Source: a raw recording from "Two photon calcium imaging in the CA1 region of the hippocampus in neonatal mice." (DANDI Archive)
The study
The authors use two-photon calcium imaging of hippocampal CA1 in awake, head-fixed mouse pups 5 to 12 days old, usually recording spontaneous movements too, to ask how pyramidal cell and interneuron activity relates to the pup's movements and whether that changes with age.

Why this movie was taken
It is one of many recordings of spontaneous activity, not chosen for what it shows. It films the CA1 pyramidal cell layer of an unanaesthetised postnatal day 7 GAD-Cre pup. Virally expressed GCaMP6s (grey, brighter when calcium rises) is in both pyramidal cells and interneurons; the tdTomato channel identifying interneurons is not shown, so the types cannot be told apart by label. One panel, 168 frames, 0 to 59.36 s, about 0.36 s apart, each averaging 3 raw frames (2515-3018 of 12500). Pixels are nominally 1 µm after 2x enlargement. Motion-corrected by the authors, edges trimmed, lightly smoothed, fixed contrast; movements can still shift the focal plane. No stimulus was given. Recorded movements: twitches at 5.8, 6.7, 7.8, 18.3-20.1, 27.4-28.7, 45.4, 47.9-49.9, 51.4, 53.5 and 54.2-55.2 s; complex movements at 30.0-34.7 s.

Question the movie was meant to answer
Which cells change in brightness, when, and how does this relate in time to the pup's movements?

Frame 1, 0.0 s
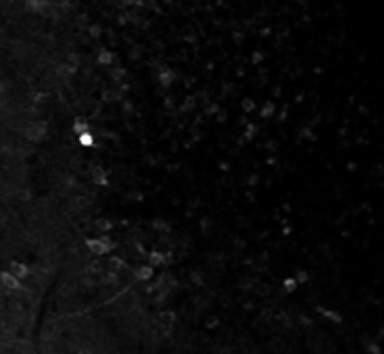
The CA1 network of this seven-day-old pup is mostly quiet, with most GCaMP6s-expressing cell bodies only faintly visible. Pyramidal cells form the packed layer and send excitatory output, while sparser GABAergic interneurons control when they fire. Spikes open voltage-gated calcium channels, and the calcium that enters binds GCaMP6s; its fluorescence takes a second or more to fade, so brief bursts appear prolonged. In other work at this age, twitches send sensory feedback to the hippocampus and are often followed by CA1 bursts. This recording can show whether cells here follow that pattern, although timing alone cannot prove that movement drives them.

Several larger somata show a bright rim around a dark centre, as expected when the indicator stays out of the nucleus, and a long, thin neurite runs close to one of them. They lie beside diffusely glowing tissue, probably neuropil, while small, dim somata crowd the other side, so the plane may cut the layer obliquely. Their larger size hints at interneurons, but shape cannot settle that. One compact soma is saturated throughout, its nucleus indistinguishable: it may be firing, or overfilled with indicator and unhealthy. Only a later rise or fall can tell. The first recorded twitch is still 5.8 s away.

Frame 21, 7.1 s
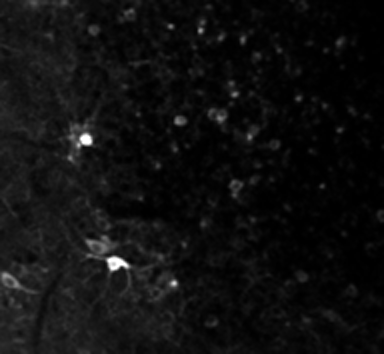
CA1 builds from single cells to broad recruitment, starting before the pup's first recorded twitch. An elongated soma beside the saturated cell and a spot beside the soma near the long neurite flare at about 1-2 s, then fade. From 3.6 s a large multipolar neuron brightens a little, a group of neighbouring somata follows by 4.6 s, and by 5.0-5.7 s scattered somata in and beside the packed layer join while the neuropil brightens. All this precedes the 5.8 s twitch, so feedback from it cannot have begun the event.

Between 6.0 and 6.4 s, after that twitch and largely before the one at 6.7 s, the multipolar neuron surges until its soma and dendrites stand out, probably from a burst of spikes. Its shape suggests an interneuron. In anaesthetised neonatal rats, limb stimulation can evoke CA1 bursts after about 0.2 s (PMC10217913), so feedback from the first twitch could contribute, but a shared drive to movement and CA1 fits too. The neuropil keeps brightening, consistent with active dendrites and axons. The dark vessel-like streak stays equally sharp, so a focal shift alone is unlikely. The saturated compact soma never dims, which favours overfilling, although saturation would hide moderate changes.

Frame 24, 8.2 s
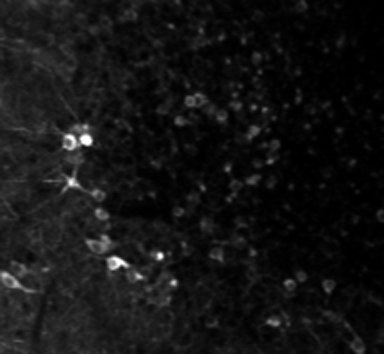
CA1 activity reaches its first peak as it passes to new cells instead of the same ones staying on. The neuropil is about twice as bright by 7.8-8.2 s as before the event began, consistent with many active dendrites and axons. The large multipolar neuron is already recovering: its thin dendrites fade faster than its soma, probably because their high surface-to-volume ratio lets them clear calcium sooner, though saturation may hide the soma's early decline. Meanwhile, two somata between it and the saturated cell brighten by 7.5 s, before the 7.8 s twitch, so that twitch cannot have triggered them, though earlier twitches might have.

The strongest new responses come at 8.2 s. A ring-shaped soma beside the saturated cell surges, and a star-shaped cell lights up along with its radiating processes, probably a second interneuron starting to burst. Other somata brighten in the packed layer, while several active at 7.1 s fade. The staggered onsets suggest successive recruitment over about a second, with sensory feedback or shared drive still possible. The vessel-like streak keeps its contrast, so a focal shift does not explain these changes.

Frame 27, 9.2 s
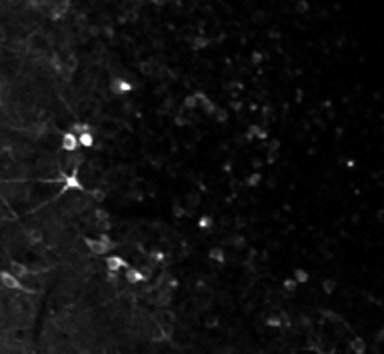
CA1's broad activity is subsiding while a few cells carry on firing strongly. The star-shaped neuron, only starting at 8.2 s, saturates at its soma by 8.5 s, and its dendrites light up far into the neuropil by 8.9 s. Calcium along the dendrites probably reflects back-propagating spikes plus synaptic input, and its hold to 9.2 s suggests a burst of many spikes. The ring-shaped soma also stays high, its cytoplasm bright around a dimmer nucleus.

New cells still join: two well-separated somata flare at 8.5 s, about 0.7 s after the last twitch, one growing much brighter by 8.9 s; a tiny spot deep among the packed cells follows. Meanwhile the two somata that led at 7.5 s fade, as do many packed-layer cells and the surrounding neuropil.

GABA release from the star-shaped cell, if it is an interneuron, could help end the event, but simple indicator decay explains the fading equally well.

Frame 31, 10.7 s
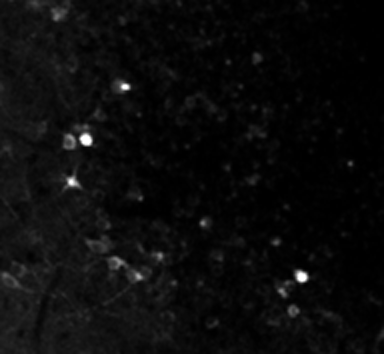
The movement-linked event keeps dying away, but a small local group now fires without any recorded movement. One soma in the lower packed layer, only moderately bright at 9.2 s, jumps by 9.6 s and climbs until it saturates by 10.7 s. Calcium that keeps building for over a second suggests repeated spiking, not one brief burst. Its adjoining partner fades meanwhile, so a focal shift or shared glow cannot explain the rise.

At 10.7 s several nearby cells join within a single frame, including a ring-shaped soma and a smaller one above, and a soma farther away brightens faintly. Local excitation or shared input could recruit such a cluster. The first cell rose more than 1.4 s after the last twitch and the others almost 3 s after it, so direct sensory feedback is an unlikely trigger, and internally generated activity is more plausible.

The star-shaped neuron loses its distal dendrites by about 10.3 s while its soma stays bright, repeating the faster dendritic recovery of the first multipolar cell. The ring-shaped soma beside the saturated cell and most packed-layer cells also decay, probably as firing stops and calcium is pumped out.

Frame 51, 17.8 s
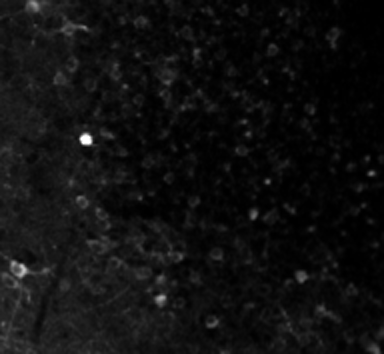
CA1 falls back to sparse firing for several seconds without movement, then recruits many cells again over a second before the next twitch. By 11.7 s, two process-bearing neurons light up along their dendrites, one of them near the vessel-like streak, and dim again over the next few seconds. At 12.8 s an adjoining pair of somata in the lower packed layer, a soma above the saturated cell and another below it brighten within the same frame, probably in bursts, and fade through 16.7 s. The soma that saturated at 10.7 s also declines, so its signal was a real transient. With no recorded movement here, these events are probably generated within the brain.

The next recruitment begins with one soma in the lower cluster at 16.7 s. By 17.1 s it is strongly bright, many packed-layer rings appear and the neuropil starts to brighten, and by 17.8 s two multipolar cells, possibly interneurons, glow into their processes. One of these, beside the vessel-like streak, has climbed steadily since 16.7 s. The twitch starts only at 18.3 s, so feedback from it cannot explain this onset; a shared upstream drive could. A small focal shift might reveal some dim rings, but not readily the steady rise of cells and neuropil.

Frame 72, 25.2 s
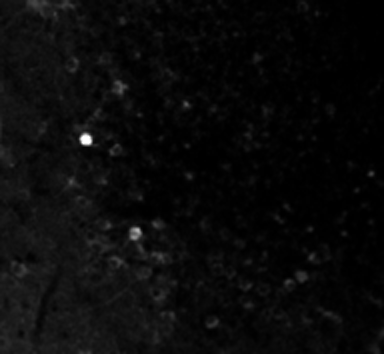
CA1 builds a large population event during the 18.3-20.1 s twitches, then falls almost silent within a few seconds. The event peaks at about 19.2 s, with many packed-layer somata bright and the neuropil roughly twice its resting brightness. Two somata stand out by then, one touching the saturated cell and a tapering one below. By 19.5-19.9 s the tapering cell's branching dendrites light up around the star-shaped neuron, which itself brightens only modestly by 20.3 s, as an adjoining lower-layer pair strengthens. The tapering cell's dendrites suggest another possible interneuron. Other somata peak around 20.6-21.7 s, after the twitches. Because the network was already rising before 18.3 s, sensory feedback may have amplified the event but did not start it.

Some rings seen at 17.8 s vanish by 19.2 s, so a small focal shift probably contributes, though it cannot readily explain the staggered peaks and gradual decay. The tapering cell's dendrites fade by 21.0 s while its soma stays bright, the same order as in earlier multipolar cells. Most cells are dim by 24.2 s, probably because firing stopped and calcium was cleared. At 25.2 s one soma fires strongly almost alone, with no recorded movement for five seconds, pointing to internally generated activity.

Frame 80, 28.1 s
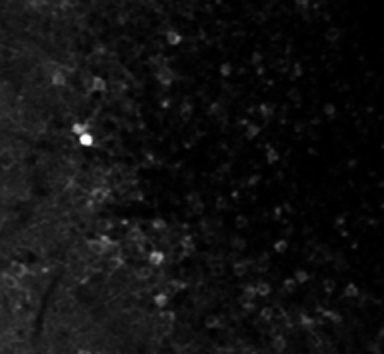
CA1 leaves its near-silence through scattered firing, then recruits more widely once the pup twitches again. The soma that fired alone at 25.2 s fades over the next two seconds, as expected when a burst ends and calcium is cleared. Meanwhile, a small lower-layer pair brightens by 25.6 s, separate somata follow at 26.3 s, and a triangular soma above the saturated cell lights up by 26.7 s. All precede the twitch at 27.4 s, so feedback from it cannot explain them.

After twitch onset, two lower-layer somata flare by 27.7 s. By 28.1 s, the soma touching the saturated cell jumps in brightness, having begun to rise faintly before the twitch, and nearby neuropil brightens, probably from active dendrites and axons. Sensory feedback may therefore be boosting a network that was already waking. Some rings and a star-shaped soma vanish while others appear, so a focal shift probably contributes, especially to the abrupt change at 28.1 s.

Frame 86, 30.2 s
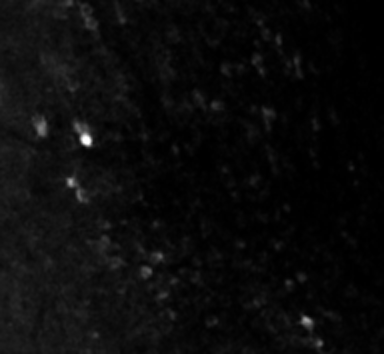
The recruitment around the 27.4-28.7 s twitches ends with a staggered burst of process-bearing neurons, probably interneurons. A multipolar cell deep in the lower packed layer, faint at 28.1 s, saturates by 28.4 s as its dendrites light up. The star-shaped neuron below the saturated cell, also just visible at 28.1 s, rises more slowly and peaks around 29.1 s. A third multipolar cell follows from 28.8 s, and a ring-shaped soma in the lower cluster flares at the same time. The vessel-like streak stays sharp throughout, so these rises are real firing. Their lag of about a second after twitch onset fits sensory feedback or a shared drive passing through the network.

From 29.1 s the neuropil and most somata dim while these cells stay bright, consistent with feedback inhibition or simple calcium clearance. One soma still flares at 29.9 s, just before the complex movement.

At 30.2 s that movement smears the cells and hides the streak, so the sudden darkening and the new shape beside the star cell cannot be read as activity.

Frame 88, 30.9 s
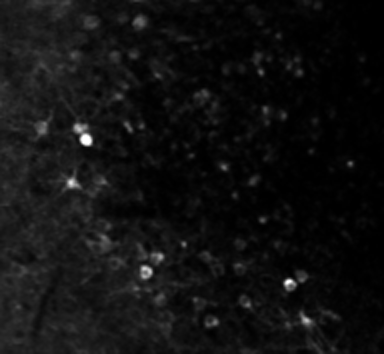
CA1 is recruited again, broadly, as the complex movement begins, with a few packed-layer neurons responding most strongly. By 30.6 s the vessel-like streak and fine dendrites are sharp again, and the odd shape beside the star-shaped cell is gone, so most of the apparent darkening at 30.2 s was motion. At nearly the same depth as before, the neuropil is about half again as bright at 30.9 s as at 29.9 s, consistent with many active dendrites and axons.

The clearest single response is in one cell of a lower-layer pair, which flares by 30.6 s and saturates around its nucleus by 30.9 s while its partner stays dim. In the lower cluster, a ring-shaped soma brightens between 30.6 and 30.9 s, but its neighbour barely changes. The star-shaped neuron rekindles by 30.6 s, its dendrites bright again, and the deep multipolar cell keeps some dendritic signal. Such selective rises point to spiking, within a second of movement onset, so sensory feedback is possible, as is shared drive.

Several somata at the layer's far edge change from rings to filled discs, so the plane is probably still shifting there and they cannot be counted as newly active.

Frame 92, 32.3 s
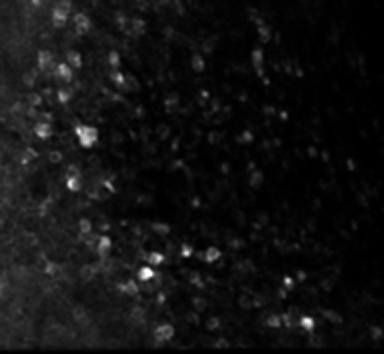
The pup's continuing complex movement now carries the imaging plane to another depth, so most change in single cells is a different slice through CA1, not new firing. By 31.3 s the star-shaped neuron loses all its dendrites within one frame and shows a rounded soma with an off-centre nucleus; its earlier calcium recoveries took seconds. The deep multipolar cell changes the same way, the usually constant saturated soma dims and later merges into a lobed cluster, and the vessel-like streak fades. Many somata appear around it by 32.3 s, some as rings with dark nuclei, as expected of resting cells newly cut by the plane.

Population activity probably continues beneath this. The neuropil's glow does not change as the plane jumps between 30.9 and 31.3 s, then brightens further by 32.3 s, which argues that it reports calcium more than depth. The ring-shaped soma in the lower cluster stays bright throughout, and two somata beyond its neighbour brighten from 31.6 to 32.3 s while that neighbour barely changes. This could be movement-related recruitment, but depth shift remains a serious alternative for single cells. The flaring cell of the lower-layer pair shrinks by 31.3 s, so its dimming cannot be read as calcium clearance.

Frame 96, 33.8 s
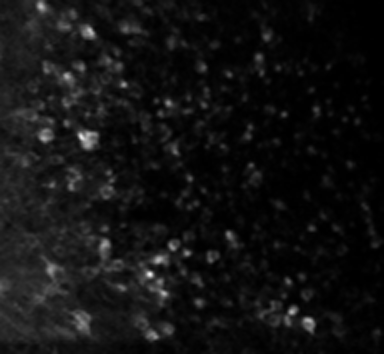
The pup's complex movement continues with CA1 held mostly at a displaced depth, so single-cell turnover is again largely anatomy rather than firing. Cells smear at 32.7 s, sharpen at about the same depth, and by 33.8 s the plane moves again: many tiny puncta replace somata on the sparse side, probably dendrites cut crosswise as the plane leaves the cell bodies. A short neurite below the lobed cluster vanishes as a ring-shaped soma appears near it, and two process-bearing cells with surrounding fibres emerge in the neuropil at 33.4-33.8 s. Arriving together with new structure, they cannot be called newly active.

The best candidate for a single cell firing is a soma in the lower cluster, which brightens by 33.1 s and stays bright while its already bright neighbour dims modestly. It could be recruited by movement feedback or shared drive, but a depth shift could mimic this. The brightest lower-layer soma shrinks to a small spot by 33.8 s, so its loss is probably plane drift, not calcium clearance. The neuropil stays nearly twice as bright as just before the movement, so a sustained population response is likely, although brighter tissue at this depth could add to it.

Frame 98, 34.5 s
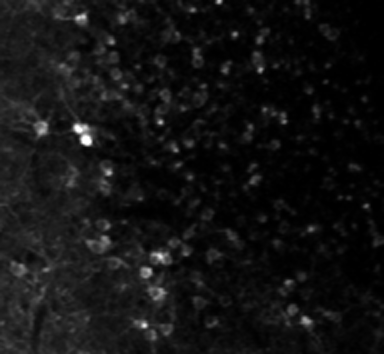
The pup's complex movement nears its end with CA1 still broadly active as the tissue settles back toward its earlier depth. The lobed cluster resolves by 34.1 s into separate compact bodies, one saturated again, so the saturated soma's earlier dimming came from depth rather than calcium. The dark vessel-like streak returns and sharpens by 34.5 s, while the two process-bearing cells seen nearby at 33.8 s disappear. Returning anatomy therefore explains many of the cells that appear.

It does not explain everything. With the plane largely restored, the neuropil is still about 1.6 times as bright as just before the movement, and the soma touching the saturated cell is brighter at 34.5 s than at any earlier time in the recording. Both suggest a network-wide response during the movement, from feedback or shared drive, whose course for single cells was hidden by the shifting plane.

The neuron beside the saturated cell changes from a round profile to a multipolar one with radiating dendrites, but its soma does not surge, so the plane has probably just reached its dendrites. The lower-layer soma that had shrunk to a spot widens into a full cell body by 34.1 s, supporting drift as the cause of its loss.

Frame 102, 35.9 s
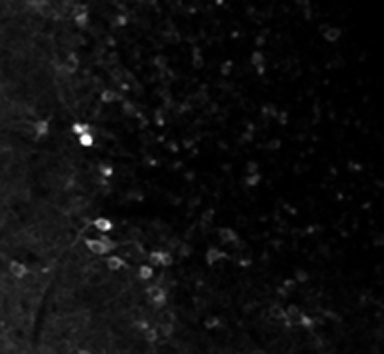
CA1 quiets as the complex movement ends at 34.7 s, while one neuron begins to fire. Neuropil and many packed-layer somata dim gradually through 35.9 s, and the multipolar cell beside the saturated soma loses much of its dendritic signal. The plane is now stable, with the saturated soma and the vessel-like streak in view, and the neuropil fades over seconds, about as slowly as after the earlier twitch events. This fits calcium clearance after reduced firing, and supports a population response during the movement rather than a purely optical change, though lingering drift may contribute.

Against this decline, a ring-shaped soma just above the wedge-shaped cell rises from 35.5 s and is far brighter by 35.9 s. Its nucleus stays dark while a thin neurite lights up toward the vessel, so calcium has probably risen in both compartments during a spike burst. The wedge-shaped cell and a smaller neighbour only sharpen and brighten modestly, which slight refocusing could explain. The burst starts almost a second after movement, so delayed feedback or internal drive could cause it.

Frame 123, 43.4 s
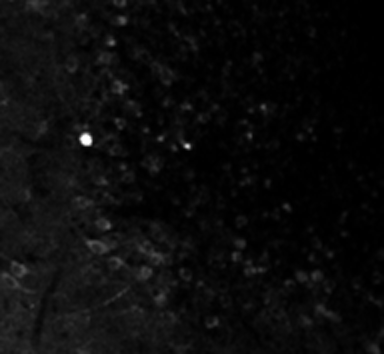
CA1 settles into a long rest of sparse, asynchronous firing, with no recorded movement and no population burst. The cell touching the saturated soma fades over several seconds while the saturated soma stays constant, so its loss fits calcium clearance better than drift.

The ring-shaped soma above the wedge-shaped cell dims by 37.0 s, then flares again with its neurite from 37.7 s, peaking at 38.0 s, before decaying over about five seconds. This second burst, three seconds after the movement, favours internal drive over delayed feedback. Other cells take turns: a soma at the far end of the layer peaks from 38.7 to 39.8 s, two packed-layer somata brighten by 39.8 s, and a multipolar cell in the neuropil beside the star-shaped neuron brightens at 40.2-40.5 s while the star-shaped neuron stays dim. A small star-shaped neuron, possibly an interneuron, lights up at 40.5-40.9 s and fades over the next second or so.

A long neurite near it outlasts its soma, so it may belong to another cell or reflect slight drift. From 42.7 s one tiny packed-layer spot flares amid mostly dim cells, peaking at 43.0 s, more than two seconds before the next twitch.

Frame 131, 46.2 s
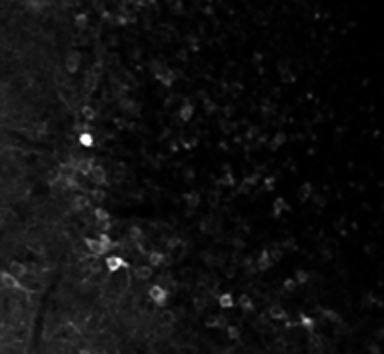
CA1 leaves its rest through a few scattered cells, then calls back neurons from earlier events around the 45.4 s twitch. By 44.8 s several lower-layer somata brighten, one clearly, and the neuropil below the saturated cell glows faintly by 45.1 s. These changes precede the twitch, so feedback from it cannot have started them. The soma above the wedge-shaped cell resolves into two rings as the long neurite fades, so slight drift probably contributes.

The large responses follow the twitch. The soma just below the wedge-shaped cell is the large multipolar neuron that surged at 6.4 s; dim at 45.1 s, it is strongly bright by 45.9 s around a darker nucleus, and a curved dendrite lights up, as expected of a spike burst. The deep multipolar cell that burst during the 27.4-28.7 s twitches flares with it. Both could be interneurons that join repeated movement-linked events. A lower-cluster ring, already rising, and a lower-layer soma brighten too. All remain bright at 46.2 s, while the leading lower-layer soma fades. Sensory feedback may therefore amplify a network already waking, though shared drive fits equally well.

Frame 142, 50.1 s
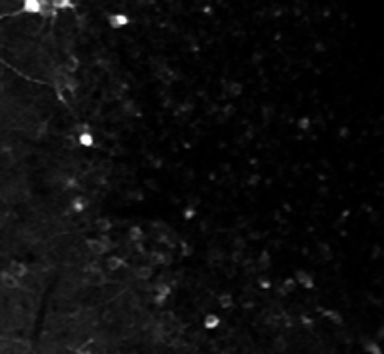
CA1 keeps passing activity from cell to cell, starting between twitches and continuing through the 47.9-49.9 s group. By 46.6 s, a soma adjoining the lower-cluster ring saturates, and a ring beside the large multipolar neuron brightens. From 47.3 s a large neuron at the edge of the imaged area rises steeply, and its core is saturated by 47.6 s. Feedback from the 47.9 s twitch started none of these.

Calcium fills the large neuron's radiating dendrites by 48.3 s, probably during a sustained burst; its shape suggests an interneuron. A compact packed-layer soma, just visible at 47.6 s, jumps at 48.0 s and peaks around 48.3-48.7 s. Three scattered somata join by 49.4 s, among them the far-end soma active at 38.7 s and one of the pair active at 12.8 s, now bright around its dark nucleus. A long, thin neurite of uncertain origin lights up. These later cells could be recruited by twitch feedback or shared drive.

By 50.1 s most earlier responders and the neuropil have dimmed gradually while the vessel-like streak remains visible, favouring calcium clearance over drift. The large neuron's dendrites fade while its soma stays saturated.

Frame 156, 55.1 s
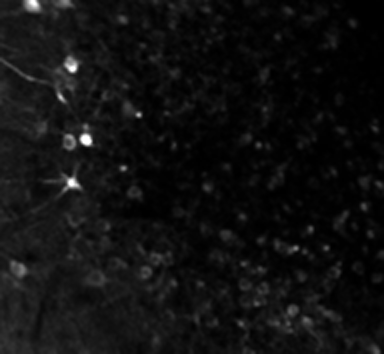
CA1 recruits a new set of cells around the 51.4-55.2 s twitches, ending in a burst from a dendrite-bearing neuron. The large neuron at the field's edge loses its dendrites by 51.9 s, and the bright lower-layer ring also fades, continuing the earlier recovery. A triangular soma below the star-shaped neuron brightens by 51.2 s, just before the 51.4 s twitch, and peaks at 51.9 s. Many packed-layer rings appear then as the long neurite fades and the vessel-like streak briefly blurs, so activity and a depth shift are mixed.

Clearer firing follows. A ring touching the saturated soma jumps at 53.0 s while that soma stays constant. A soma near the neurite, only a dim ring at 53.3 s, rises by 53.7 s and is saturated by 54.0 s, within half a second of the 53.5 s twitch and before the one at 54.2 s. The deep multipolar cell brightens again at 53.7 s.

Between 54.7 and 55.1 s, late in the 54.2-55.2 s bout, the star-shaped neuron below the saturated cell lights up into its dendrites, probably from a spike burst. The neurite's return suggests refocusing, but the star cell was faint at 50.1 s with that neurite in view, so focus alone is unlikely. Twitch feedback or shared drive could recruit these cells.

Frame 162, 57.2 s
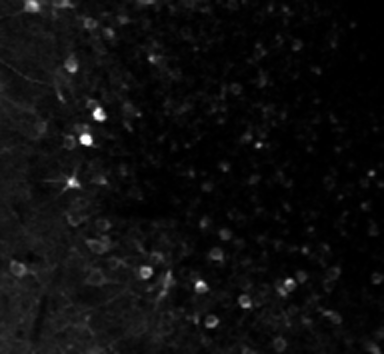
CA1 answers the end of the 54.2-55.2 s twitch bout with staggered recruitment of separate neurons, lasting about two seconds after movement stops. A lower-layer ring, dim at 55.1 s, flares around its dark nucleus by 55.5 s; a soma farther along the layer rises with it and peaks around 55.8-56.2 s. Another ring follows at 55.8 s. A soma between them starts at 56.5 s and is still climbing at 57.2 s, while the first ring fades. Another, just above the saturated cell, appears at 56.5 s and saturates by 56.9 s, probably in a burst. This sequence fits delayed feedback or shared drive spreading through local circuits, though the later cells could be firing spontaneously.

The star-shaped neuron gradually loses its dendritic signal, as expected of calcium clearance. Between 55.5 and 56.2 s many dim rings appear while small packed-layer bodies vanish, so a depth shift probably contributes; the streak-like process that emerges at 56.5 s is therefore ambiguous.

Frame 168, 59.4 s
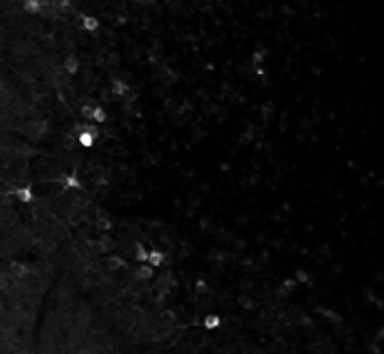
CA1 keeps generating scattered firing more than two seconds after the last twitch, with multipolar neurons, possibly interneurons, firing nearly together. By 57.9 s a cell beside the star-shaped neuron, invisible at 57.6 s, lights up into its dendrites; it peaks near 58.3 s as the star cell's dendrites rekindle, and both then dim. Two adjoining lower-layer somata strengthen over the same frames, so shared input is plausible. A small focal shift probably contributes, since the wedge-shaped cell and streak-like process fade just then, but the continued rise and gradual decay favour calcium.

Others follow alone: a ring-shaped soma at the layer's far edge brightens by 59.0 s, and a lower-layer ring that had been fading flares again at 59.4 s with a thin neurite, as expected of a new burst. The soma above the saturated cell dims steadily.

Over the minute, strong recruitment often accompanied or followed twitches, but cells also fired before twitches and during rest, so movement feedback alone cannot explain the activity.

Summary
In this P7 CA1 network, pyramidal cells provide excitation, interneurons restrain them, and GCaMP6s reports the calcium that enters during spiking. Recruitment was staggered, with different cells taking turns over seconds. Firing built up from 3.6 s and became broad around the first twitches (peak about 8 s), with two multipolar neurons, possibly interneurons, lighting up into their dendrites. Sparse firing followed without movement, then a larger event began by 17.1 s, peaked at 19.2 s during the 18.3-20.1 s twitches and was mostly over by 24.2 s. Process-bearing cells fired strongly again around the 27.4-28.7 s twitches.

At the start of the complex movement (30.0-34.7 s) the neuropil brightened by about half, with several bright cells. Other depths then came into focus, so turnover of single cells was largely anatomical, but the neuropil stayed bright and faded over seconds once the plane had returned, which points to a population response. CA1 next rested with asynchronous firing until about 44 s. Later twitches accompanied successive groups, including multipolar neurons from earlier events (45.9 s), and firing continued to 59.4 s. Inhibition could help end these events, but calcium clearance explains the fading equally well.

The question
The movie answers partly. Packed-layer somata and multipolar neurons rise around or within about two seconds after many twitches (6.0-8.9, 19.2-21.3, 27.7-29.1, 45.9, 53.7-54.0 and 55.1-56.9 s), and every strong neuropil surge overlaps recorded movement. For the four movement bouts after longest stillness (5.8, 18.3, 27.4 and 45.4 s), overall brightness climbed in the first 0.75 s faster than in any of 3,000 time-shifted comparisons, though four bouts is few. Some cells rise before recorded twitches (3.6-5.7, 17.1, 26.3-26.7, 44.8, 47.3 and 51.2 s), and others fire during rest (9.6-10.7, 12.8, 25.2 and 38.0 s). Feedback from recorded twitches alone therefore cannot explain the activity, although it may amplify it. Shared drive also fits. During the complex movement the neuropil response is readable, but most single cells are not because the plane shifts (30.2 and 31.3-34.1 s). Cell types stay unknown, and one minute cannot exclude chance timing for the earlier rises.

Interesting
1. Neighbouring multipolar neurons light up nearly together (57.9-58.6 s), both still bright at 59.4 s. This could mean shared input or electrical coupling between interneurons. Confidence is low: one fired without the other at 40.5 s, the other alone at 8.2, 29.1 and 55.1 s, and a focal shift is possible. Use the tdTomato channel, correlate the pair over the full recording, then make paired patch recordings with gap junctions blocked.

2. Population activity starts before twitches, notably 1.2 s before at 17.1 s. Activity also rises more than half a second before some recorded movements in this pup's stratum oriens recording and in another P7 pup. In week-old rats motor-command activity leads twitches by only 20-40 ms (PMC6281370), so a simple command copy is too late; a slower brain-state change or undetected small movements may explain it. The early rise is fairly certain, its link to twitching is not, and over seven movement bouts it is not distinguishable from chance. Test with EMG, faster volumetric imaging and time-shuffled controls.

3. Multipolar and other dendrite-bearing cells repeatedly lose dendritic signal before somatic signal (8.9-10.3, 19.9-21.0, 28.8-29.9 and 48.3-51.9 s). Thin processes may clear calcium faster, or somatic saturation may hide its early decay. The pattern is fairly certain, its cause is not. Test with unsaturated dendrite-soma imaging during evoked spike trains, while blocking calcium extrusion.

